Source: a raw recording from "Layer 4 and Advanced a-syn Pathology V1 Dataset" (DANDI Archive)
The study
Alpha-synuclein preformed fibrils, which seed Lewy-like aggregates, were injected into mouse primary visual cortex (V1), and neuronal calcium was imaged there in vivo months later. The file does not say whether this mouse received fibrils or was a control.

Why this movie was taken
It is one of many recordings collected to follow V1 activity at an advanced stage (11-13 months after injection; here 13). It is a live Thy1-jRGECO1a mouse under two-photon imaging. jRGECO1a is a red calcium indicator in excitatory neurons; it brightens when they fire and does not label aggregates. The run is labelled DG, read as drifting gratings; stimulus times are not stored. Left: fluorescence, fixed contrast. Right: dF/F in the same field against each pixel's 30th percentile in this clip, black 0% to white +33%; fine speckle is noise and embossed edges are tissue motion. The clip is raw frames 283-882 of 1500 at 10 Hz, 4 averaged per frame (0.4 s), 0-59.6 s, so brief events are blurred. Frames were rigidly aligned (up to 5 px) and smoothed in time and space; bleaching was not corrected. Scale is unknown; the view may be rotated or mirrored. The excerpt was not chosen for its content.

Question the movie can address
Does fluorescence change during the run, and if so where, when, and is it local or field-wide?

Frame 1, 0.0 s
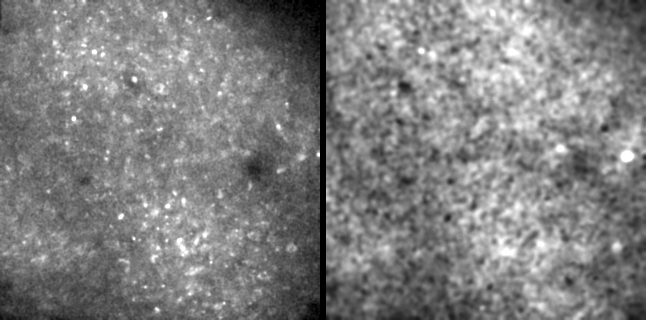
Excitatory neurons of mouse V1 fill this field, their cell bodies embedded in a dense neuropil of dendrites and axons. When they fire, calcium enters through voltage-gated channels, binds jRGECO1a and brightens it; extrusion and buffering then dim it again over hundreds of milliseconds. In healthy V1, drifting gratings drive neurons tuned to particular orientations and directions, while arousal and locomotion shift activity across the whole population. The wider study asks whether advanced alpha-synuclein pathology alters such activity, but this mouse's treatment is unknown and aggregates are invisible here.

At the outset, the neuropil gives a diffuse glow studded with compact bright puncta and a few ring-like profiles, probably somata with indicator-free nuclei. The puncta may be processes cut in cross-section, or jRGECO1a held in lysosomes, which is known for this indicator; brightness alone does not mean firing. The dark round gap is probably a blood vessel.

Most of the tissue already sits moderately above its own low baseline, which fits shared neuropil activity, though uncorrected bleaching could also raise early frames. A few compact sites, notably one beside the vessel and one farther toward the field's edge, stand out more strongly and are candidates for locally active cells or processes.

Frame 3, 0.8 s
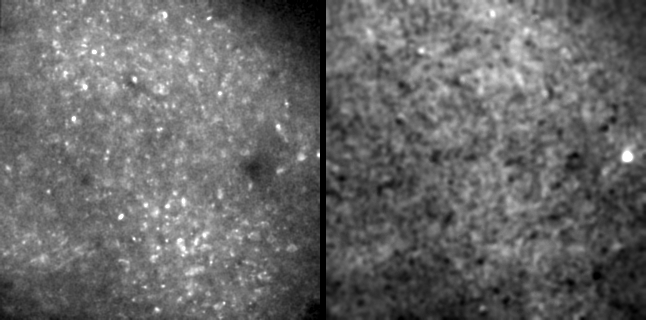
The shared calcium signal is falling: over 0.8 s most of the neuropil dims toward its baseline, most clearly in the tissue below and beyond the vessel. Bleaching is normally too gradual for so quick a drop, so this is probably indicator decay after a bout of population activity that began before the clip. A small axial shift of the brain could contribute, because rigid alignment cannot correct it. Whether a grating ended or arousal changed cannot be told.

Individual sites follow different time courses. The spot beside the vessel is gone by 0.4 s, as expected for a brief transient or slight movement. A ring-like profile, probably a soma, fades more gradually, consistent with calcium being cleared from one cell after firing. The compact site near the field's edge stays at the display ceiling while its surroundings dim, so that cell or process probably has its own sustained calcium elevation, although saturation would hide a partial decline.

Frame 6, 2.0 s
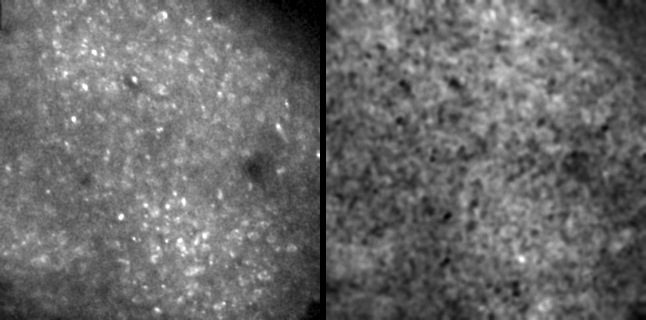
The locally active cell or process near the field's edge is recovering from its calcium elevation. Its signal drops sharply by 1.2 s and is essentially gone by 1.6 s, a pace that fits calcium extrusion and jRGECO1a unbinding once firing stops. The earlier "sustained" elevation therefore now looks like a transient ending within about two seconds. The tissue hardly moves over this second, so displacement is a poor explanation.

The neuropil reverses its decline: after a low near 1.2 s it brightens modestly by 2.0 s, especially in the tissue below the vessel, while the vessel stays dark. Bleaching cannot cause a rise, so shared synaptic and dendritic activity has probably resumed, although an axial shift could contribute.

A different compact site, within the punctum-rich patch below the vessel, brightens at 1.6 s and persists at 2.0 s. With so little lateral movement, it is more likely a newly active cell or process than a displaced punctum, though refocusing remains possible.

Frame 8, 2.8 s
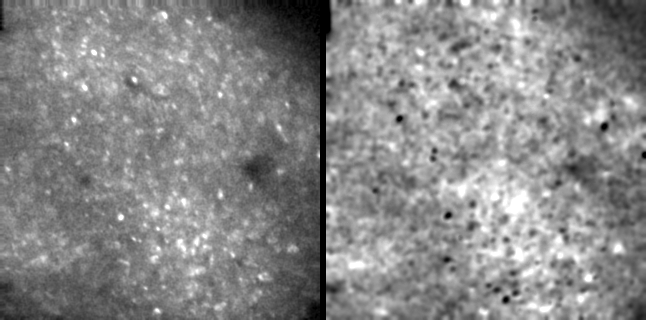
Shared activity in V1 is strengthening: the rise that began by 2.0 s continues through 2.4 s and accelerates by 2.8 s across most of the neuropil. It peaks between the vessel and the punctum-rich patch, where a broad area reaches the display ceiling. Signal this diffuse probably sums calcium in many dendrites and axons, driven by visual input or arousal; without stimulus times, these cannot be separated.

Many of the brightest puncta stay at or near baseline, appearing as dark dots in the dF/F. This weakens the idea that they are active processes and fits indicator trapped in lysosomes, although a very bright baseline also shrinks any fractional change.

The focal plane has probably shifted too: some puncta dim and a dark, vessel-like streak emerges beside the small upper gap. Movement may therefore explain some compact changes and inflate the rise. The site that lit up at 1.6 s no longer stands out from its brighter surroundings, so its independent activity remains unproven.

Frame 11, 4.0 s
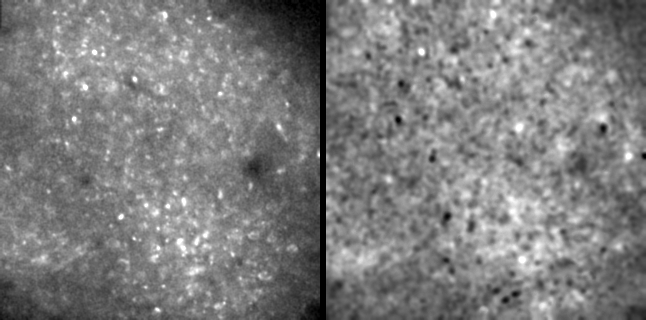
The shared calcium signal in V1 subsides from its peak at 2.8 s, then steadies at a raised level. The broad patch between the vessel and the punctum-rich area retreats from the display ceiling by 3.2 s, probably as indicator decays while population activity wanes. Most neuropil dims further by 3.6 s, but by 4.0 s the fall has stopped and the field is level or slightly brighter. Clearance alone would keep dimming it, so shared input has probably continued or resumed.

The cell or process near the field's edge brightens again by 4.0 s, at the same place as its transient in the first second. A second rise at one spot makes a repeatedly active neuron plausible.

From 3.6 s, puncta sharpen or shift slightly and dark dots change shape, so movement now contributes. Those dots therefore probably include displaced puncta, making the earlier inference of lysosomal trapping less secure. It also clouds a compact site in the neuropil above and beside the vessel, which emerges at 3.6 s and stands out at 4.0 s: its onset coincides with the tissue shift, so an independent calcium rise is unproven.

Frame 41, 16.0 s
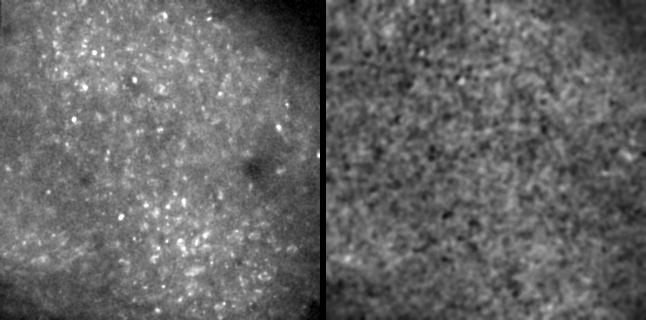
V1's shared calcium signal now rises and falls in repeated bouts rather than decaying steadily. After 4.0 s the neuropil dims to a low at 5.2 s, then bouts peak at 8.0, 11.6 and 16.0 s, each lifting fluorescence across the whole field by about 7-8%; a smaller one comes at 14.4 s. The main peaks are about 4 s apart. Bleaching cannot produce these rebounds, so population input probably waxes and wanes. So even a spacing hints at external pacing, probably by gratings, though stimulus times are missing. The lows also sink, which bleaching may explain.

The cell or process near the field's edge brightens on the same cycle, at 4.4-4.8, 8.4 and 12.4-12.8 s, each time about half a second after the neuropil peaks, and begins to return at 16.0 s. Recurrence at one spot with a fixed delay is hard to explain by displacement; it is probably one neuron repeatedly recruited by the same drive. A site in the punctum-rich patch joins at least the bout at 11.6-12.0 s.

Many dark dots have faded by 16.0 s although the neuropil again sits above baseline, favouring displaced puncta over lysosomal trapping as their cause.

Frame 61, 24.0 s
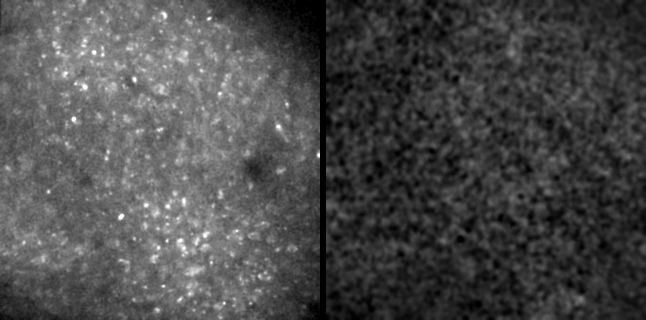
V1's shared activity completes another cycle, falls to its lowest level so far and begins to recover. The bout at 16.0 s dies away by 17.6 s. The neuropil then climbs slowly to a broad peak at 20.0-20.4 s, drops by nearly a tenth to a low at 21.2 s and climbs again through 24.0 s. The peaks at 16, 20 and 24 s keep the earlier spacing of about 4 s. Bleaching probably lowers the overall level but cannot explain the rebounds, so population input most likely wanes and returns on a regular schedule.

The cell or process near the field's edge fires with this cycle rather than on its own: it brightens as the 16 s bout decays, then again at 20.0-20.8 s, still bright while the neuropil dims around it, and is gone by 21.6 s. Its repeated return at one place, slightly after each shared peak, strengthens the case for a single neuron recruited by the same drive. A small cluster at the far border of the punctum-rich patch also fades after 20.4 s, less distinctly.

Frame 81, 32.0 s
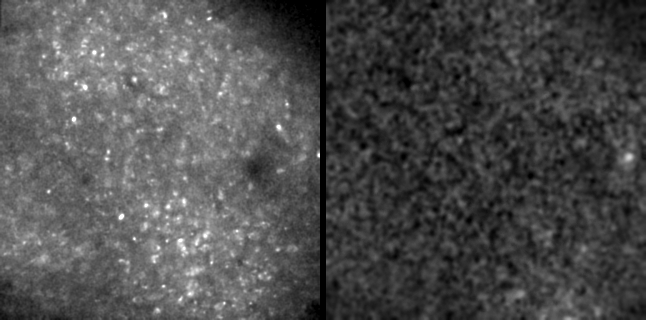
V1 falls quiet after 24.0 s, passes through one strong bout of shared activity, then enters another. The neuropil drops to a low at 25.2 s, stirs weakly near 26.4 s and surges at 27.6-28.0 s, lifting fluorescence by about 10% across the field: some 15% below the vessel against 6% in the upper neuropil. It decays from 28.4 s to a deep low at 30.4 s, then climbs to 32.0 s. Both bouts keep the 4 s rhythm. The larger one coincides with smeared puncta and dark dots, so the brain was moving. Arousal or locomotion, known to raise V1 activity, may have added to the response, but motion could also inflate the signal. The rise to 32.0 s occurs with sharp puncta, so population input is its likeliest cause.

A compact site at the margin opposite the vessel brightens to a peak at 28.4 s and outlasts the smearing at 28.8 s, probably a locally active cell or process. The familiar site near the field's edge, beyond the vessel, brightens at 28.4 s and again at 32.0 s, the second time with sharp puncta. That favours local calcium entry in the same neuron active in earlier cycles.

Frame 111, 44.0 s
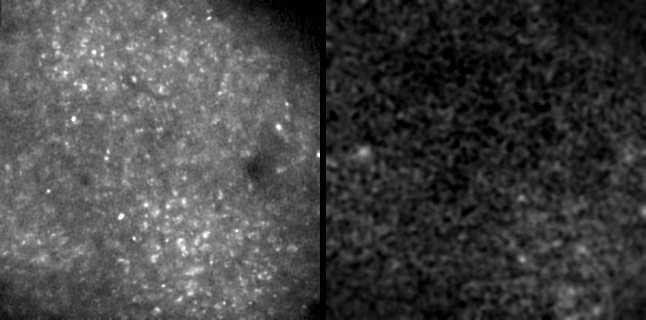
V1 cycles through several more bouts of shared activity, with quiet gaps between them, and begins a new one. The neuropil falls after 32.4 s to a low at 33.6 s, then rises at 36.0 and 40.0 s, with a smaller rise at 38.0 s. It sinks again by 41.2 s, stirs faintly at 42.0 s and is flat at 43.2 s, about as low as at 33.6 s. The rise to 44.0 s begins together across the field, within about a tenth of a second, but is larger below the vessel (about 13%) than in the upper neuropil (about 5%). Such uneven gain fits regionally different synaptic input better than a uniform optical change. The upper neuropil looks later partly because it has dimmed further below its baseline. The puncta stay sharp, so axial motion explains these swings poorly.

One compact site in the punctum-rich patch brightens with the bouts at 36.4, 40.0-40.4 and 44.0 s in the same place, probably a cell or process repeatedly recruited by the shared drive. Another lights up at 44.0 s across the field from the vessel, where it barely responded to earlier bouts, favouring local calcium entry.

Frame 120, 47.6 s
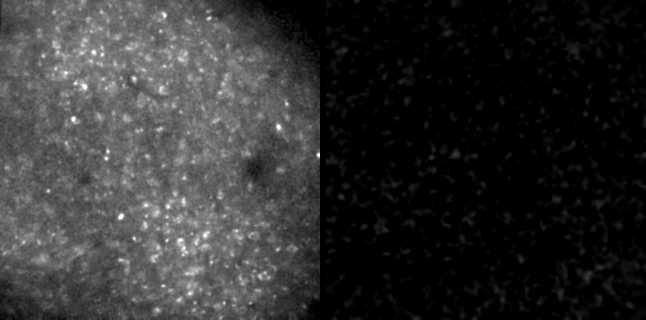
V1's bout at 44.0-44.4 s is short, and the network returns to quiet before the next one. The neuropil dims across the field by 44.8 s and sits near or below baseline almost everywhere by 45.2 s. This fall is too fast for bleaching and occurs with sharp puncta and a steady vessel outline, so calcium is probably being cleared as synaptic drive wanes. A small rise follows at 45.6-46.0 s, about 2 s after the bout's peak, as at 38.0 and 42.0 s. This may be a weak second phase of each cycle, perhaps a response to stimulus offset. The field is almost blank at 46.8-47.2 s, then stirs again at 47.6 s. Resting fluorescence has by now fallen about a tenth since 10 s, so much of this blankness is a lowered starting level rather than unusually deep silence.

Local signals briefly outlast the shared one. The sites across from the vessel and in the punctum-rich patch remain visible at 44.8 s, as does the edge site beyond the vessel, which again peaks slightly after the neuropil. All three are gone by 45.2 s, consistent with brief calcium transients in individual cells or processes.

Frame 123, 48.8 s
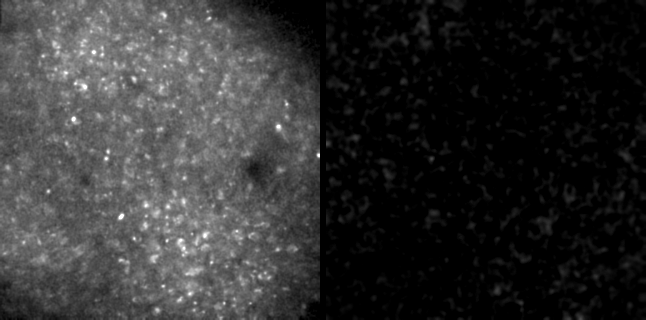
V1 produces another full bout of shared activity, then falls quiet. The neuropil brightens across the whole field at 48.0 s, holds through 48.4 s and is back near baseline by 48.8 s. It looks faint because the slow decline has lowered its starting level. From the low at 47.2 s fluorescence actually rises about 9%, at least as much as in the bouts near 8 and 12 s. The gain is greater below the vessel (about 13%) than in the upper neuropil (about 8%), which fits uneven synaptic input better than a uniform optical change. Undiminished bouts also argue against waning drive as the main cause of the slow decline. The streak beside the small upper gap fades slightly from 48.4 s, suggesting a small axial shift as the signal ends.

One compact site in the punctum-rich patch rises well above this shared signal at 48.0 s, persists at 48.4 s and is gone by 48.8 s. It also brightened with the bouts at 40 and 44 s, so it is probably a cell or process recruited again. Its curved tail and the dark dot beside it at 48.4 s suggest that a displaced punctum contributes. A weaker site toward the patch's far border appears only at 48.0 s, too briefly to call activity.

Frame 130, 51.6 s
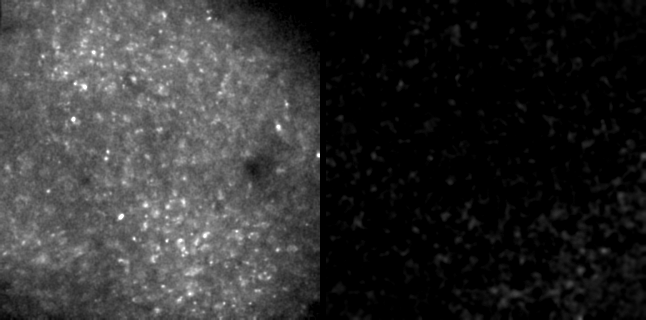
V1 now settles into a flat quiet stretch, then begins another shared rise. The neuropil's last faint signal at 48.8 s is gone by 49.2 s, and fluorescence stays level for about two seconds, through 51.2 s, without the small mid-cycle rise seen after some earlier bouts. Shared synaptic drive is probably low, but signal below the display floor is hidden, so this is not proof that firing stopped.

At 51.6 s the neuropil brightens everywhere, by about 4% below the vessel and 2% in the upper neuropil. It looks confined to the tissue below the vessel and along the far side of the punctum-rich patch because the rest has dimmed further below its baseline. The puncta stay sharp, and bleaching cannot produce a rise, so returning shared input is likely, arriving about 4 s after the previous onset.

A few compact sites at the patch's far border glow faintly, one in the same place from 49.2 s onward. That site is brighter than it was near 10 s although the field has dimmed, so slow drift into focus fits better than repeated firing or slower bleaching.

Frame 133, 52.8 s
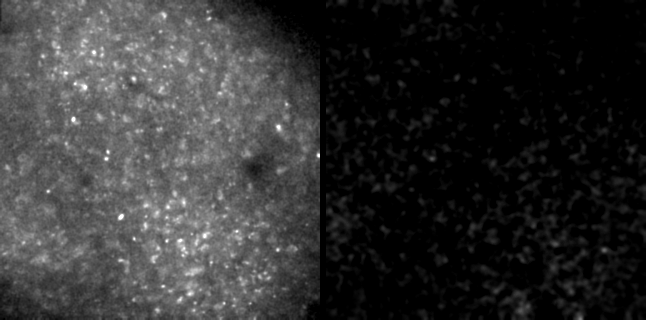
V1 produces another short bout of shared activity, then falls back toward quiet. The stirring at 51.6 s proves to be its onset: the neuropil brightens field-wide by 52.0 s, most strongly below the vessel and beyond the punctum-rich patch, holds through 52.4 s and is nearly back to baseline by 52.8 s. Fluorescence gains about 12% below the vessel and 6% in the upper neuropil, starting at the same moment everywhere. Bleaching cannot cause the rise, and its uneven size favours synaptic drive over a uniform optical change, although stray light or a slight axial shift could add to it. Shared peaks have now recurred about every 4 s since 4 s, a regularity that favours grating-locked drive over spontaneous arousal; without stimulus times this is not proof.

One compact site in the punctum-rich patch rises and falls with the bout, as in several earlier ones, probably a cell or process recruited by the same input. Its curved tail and neighbouring dark area at 52.4 s mean displacement may contribute, as at 48.4 s. The site at the patch's far border also brightens at 52.0-52.4 s and dims with the neuropil, over the faint glow it keeps between bouts.

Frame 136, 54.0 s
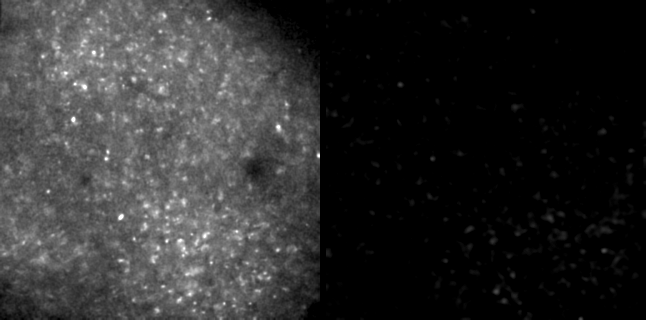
V1 drops back into quiet, and the bout that began around 51.6 s is fully over. The neuropil's last weak signal at 52.8 s is gone by 53.2 s, and almost all tissue stays at or below baseline through 53.6 s. That speed fits calcium clearance after synaptic drive wanes rather than bleaching, although signal below the lowered floor is hidden.

At 54.0 s fluorescence rises by only 1-2%, but across the whole field; it is visible mainly below the vessel and beyond the punctum-rich patch, where the tissue sits closest to its baseline. It comes roughly 2 s after the bout, like the small rises at 42.0 and 46.0 s, so it may be a weak mid-cycle response, perhaps to stimulus offset, rather than the next bout arriving early. The streak beside the small upper gap is also clearer than at 53.6 s, so a slight axial shift could contribute.

The compact site at the patch's far border glows almost unchanged through the silence, fitting a punctum that has drifted into focus better than firing.

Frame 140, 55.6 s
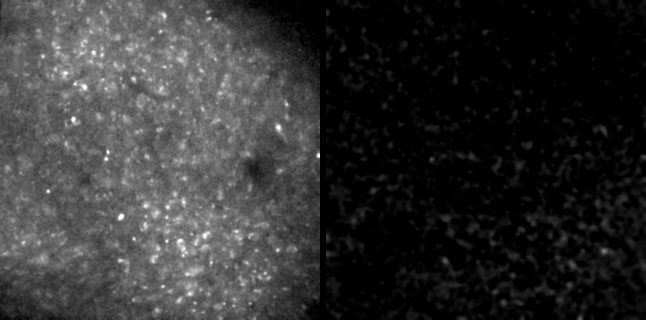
V1 stays quiet for about another second, then begins a further rise in shared activity. The faint stirring at 54.0 s does not grow into a bout: the neuropil is almost blank at 54.4 and 54.8 s. It then brightens at 55.2 and 55.6 s throughout the field, by about 6% below the vessel and 3% in the upper neuropil, which still looks blank because it has dimmed further below its baseline. Bleaching cannot cause this rise, and returning synaptic input to dendrites and axons is the likeliest source. The puncta stay sharp and the streak was already visible during the silence, although a slight axial shift remains possible.

This onset, about 4 s after the last, extends the rhythm that has run through most of the recording. Grating drive is its likeliest pacemaker, though unproven without stimulus times.

The compact site at the patch's far border brightens from 54.8 to 55.6 s, ahead of most neuropil. The streak becomes most distinct from 54.4 s, just before, so a small focal shift probably brightens the site; an early local calcium response is possible.

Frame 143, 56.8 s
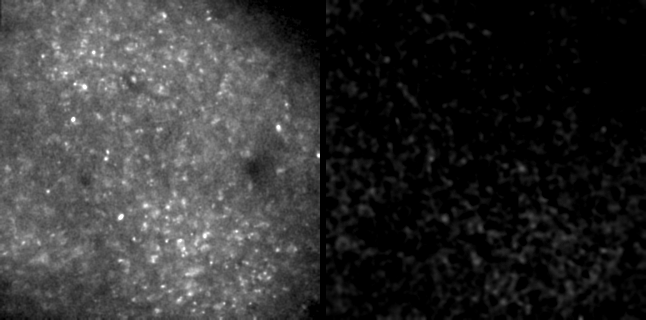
V1's rise at 55.6 s grows into another short bout of shared activity, then collapses. The neuropil brightens by 56.0 s, peaks at 56.4 s and falls most of the way to baseline by 56.8 s. From the preceding low, fluorescence gains about 7% over the field: some 11% below the vessel and 5% in the upper neuropil, whose response is smaller but not later. This uneven rise precedes any clear loss of the streak beside the small upper gap, so shared synaptic input is its likeliest source, with calcium clearance following.

The streak then fades at 56.4 s, so a slight axial shift may shape the decline. Measured sideways movement, however, has been no greater during bouts than between them, so movement is a poor explanation for the regular spacing itself.

Several compact sites in the punctum-rich patch peak at 56.4 s beside dark dots, so displacement probably contributes; one of them has brightened in most recent bouts and is the likeliest true response. The far-border site begins to dim while its surroundings stay bright, arguing against added neuropil signal and favouring an axial shift.

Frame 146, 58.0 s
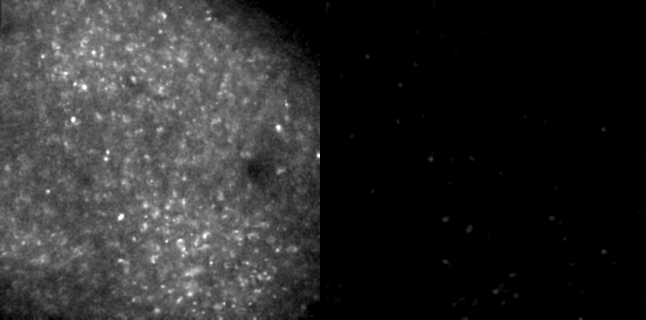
V1 returns to quiet, and the bout that began near 55 s is over. The neuropil's remaining signal at 56.8 s is almost gone by 57.2 s and stays at or below baseline through 58.0 s. The quick fall fits calcium clearance as synaptic drive wanes, while resting fluorescence is now at its lowest of the recording, so weaker signals would be hidden.

What remains is a scatter of faint compact sites, nearly fixed in place from 57.6 to 58.0 s. Many coincide with bright puncta, including some well away from the punctum-rich patch. Brief firing would not light so many together while the neuropil is quiet. The clearest of them are brighter now than near 10 s, by roughly a tenth, although the field has dimmed by about as much. Resistance to bleaching cannot raise fluorescence, and most bright puncta have dimmed along with the field, so slow drift of these few into focus is the likeliest cause.

The streak beside the small upper gap is somewhat clearer again at 57.2 s, then fades during the silence. Small axial shifts are therefore not confined to bouts.

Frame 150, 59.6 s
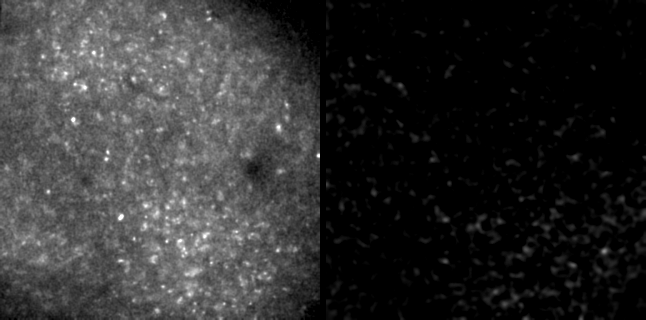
V1 stays quiet for about another second, then stirs again as the clip ends. The neuropil is almost blank through 58.8 s, then brightens across the field at 59.2 and 59.6 s, by about 5% below the vessel and 2% in the upper neuropil. It is visible mainly below the vessel because that tissue responds more and has dimmed least, not because it starts first. Bleaching cannot cause a rise, so returning synaptic input is likely. The signal is weak and grainy in the final frame, however, where end-of-clip smoothing may exaggerate noise, so a full bout is unproven.

The timing, about 4 s after the last onset, again fits the rhythm, though grating drive still needs stimulus times.

The compact site at the patch's far border brightens by 59.2 s, ahead of most neuropil, as it did before the previous bout. But the streak beside the small upper gap becomes clearer from 58.8 s, as it did then too. The two changes coming together favour a small axial shift over an early calcium response, without excluding one.

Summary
Excitatory neurons in this V1 field admit calcium when they fire, jRGECO1a brightens, and clearance dims it within about a second. Dendrites and axons sum this into a shared neuropil signal. That signal rises in bouts near 4, 8, 12, 16 s and so on to 56 s, with another starting at 59.6 s: a steady period of 4.0 s. The highest peak, at 2.8 s, falls off this beat and coincides with brain movement. Smaller rises follow some bouts by about 2 s (38, 42, 46 and 54 s).

The bouts do not fade. Each still lifts fluorescence by 7-9% from 44 to 56 s, as much as near 8 and 12 s. The "near-silence" late in the clip arises because resting fluorescence has fallen about 10% since 10 s, below the fixed baseline. Bleaching probably explains much of that, with some focal drift. All regions rise together, within about 0.1 s, but tissue below the vessel gains about twice the percentage of the upper neuropil. A neuron or process near the field's edge brightens on the same cycle, clearest to 32 s, about half a second after the neuropil.

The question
Largely answered. Fluorescence clearly changes. The dominant change is shared, field-wide and rhythmic, for example rising at 27.2-28.0, 43.2-44.0, 47.2-48.0 and 51.2-52.0 s and falling within about a second. It is graded across the field, strongest below the vessel. Local changes are fewer: the edge site and one site in the punctum-rich patch recur with the cycle, and a site across from the vessel lights once, at 44.0-44.8 s. Several others may be displaced puncta. The same 4 s component appears in three other grating runs, one from this mouse at the same age, one from it two months earlier and one from another mouse, in which some beats are missing. The pacing therefore probably comes from the protocol. Stimulus times and treatment are missing, so the movie cannot prove grating responses or say anything about alpha-synuclein pathology.

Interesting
1. The 4 s rhythm is probably grating-locked synaptic drive. In other mice, V1 neuropil responds to gratings more reliably than nearby somata and coherently over at least 200 µm [PMC5519560]. I am confident of the rhythm and moderately confident of the cause. Monitor light leak is a live rival for part of it: the swing hardly scales with local brightness, and even the vessel's dark core swings about 70% as much as its surroundings, although out-of-focus neuropil could also do this. A uniform leak cannot explain the regional differences or the delayed edge site. Movement is no greater during bouts than between them. Align to stimulus times and record with the excitation laser off.

2. Tissue below the vessel responds about twice as strongly as the upper neuropil, without leading it. This may reflect retinotopy, uneven input, or more non-responsive fluorescence diluting the upper signal. Confidence in the difference is high, in its cause low. Map receptive fields.

3. Bright puncta swing no more than the neuropil around them, as expected of non-responsive jRGECO1a in lysosomes, where it is known to collect [PMC4846379; PMC6181368]. Confidence is moderate. The few that glow at 57.6-58.0 s have brightened while most puncta dimmed, so slow focal drift explains them better. Stain for LAMP1, image z-stacks, and compare control with fibril-injected mice, since lysosomal changes could matter to pathology.

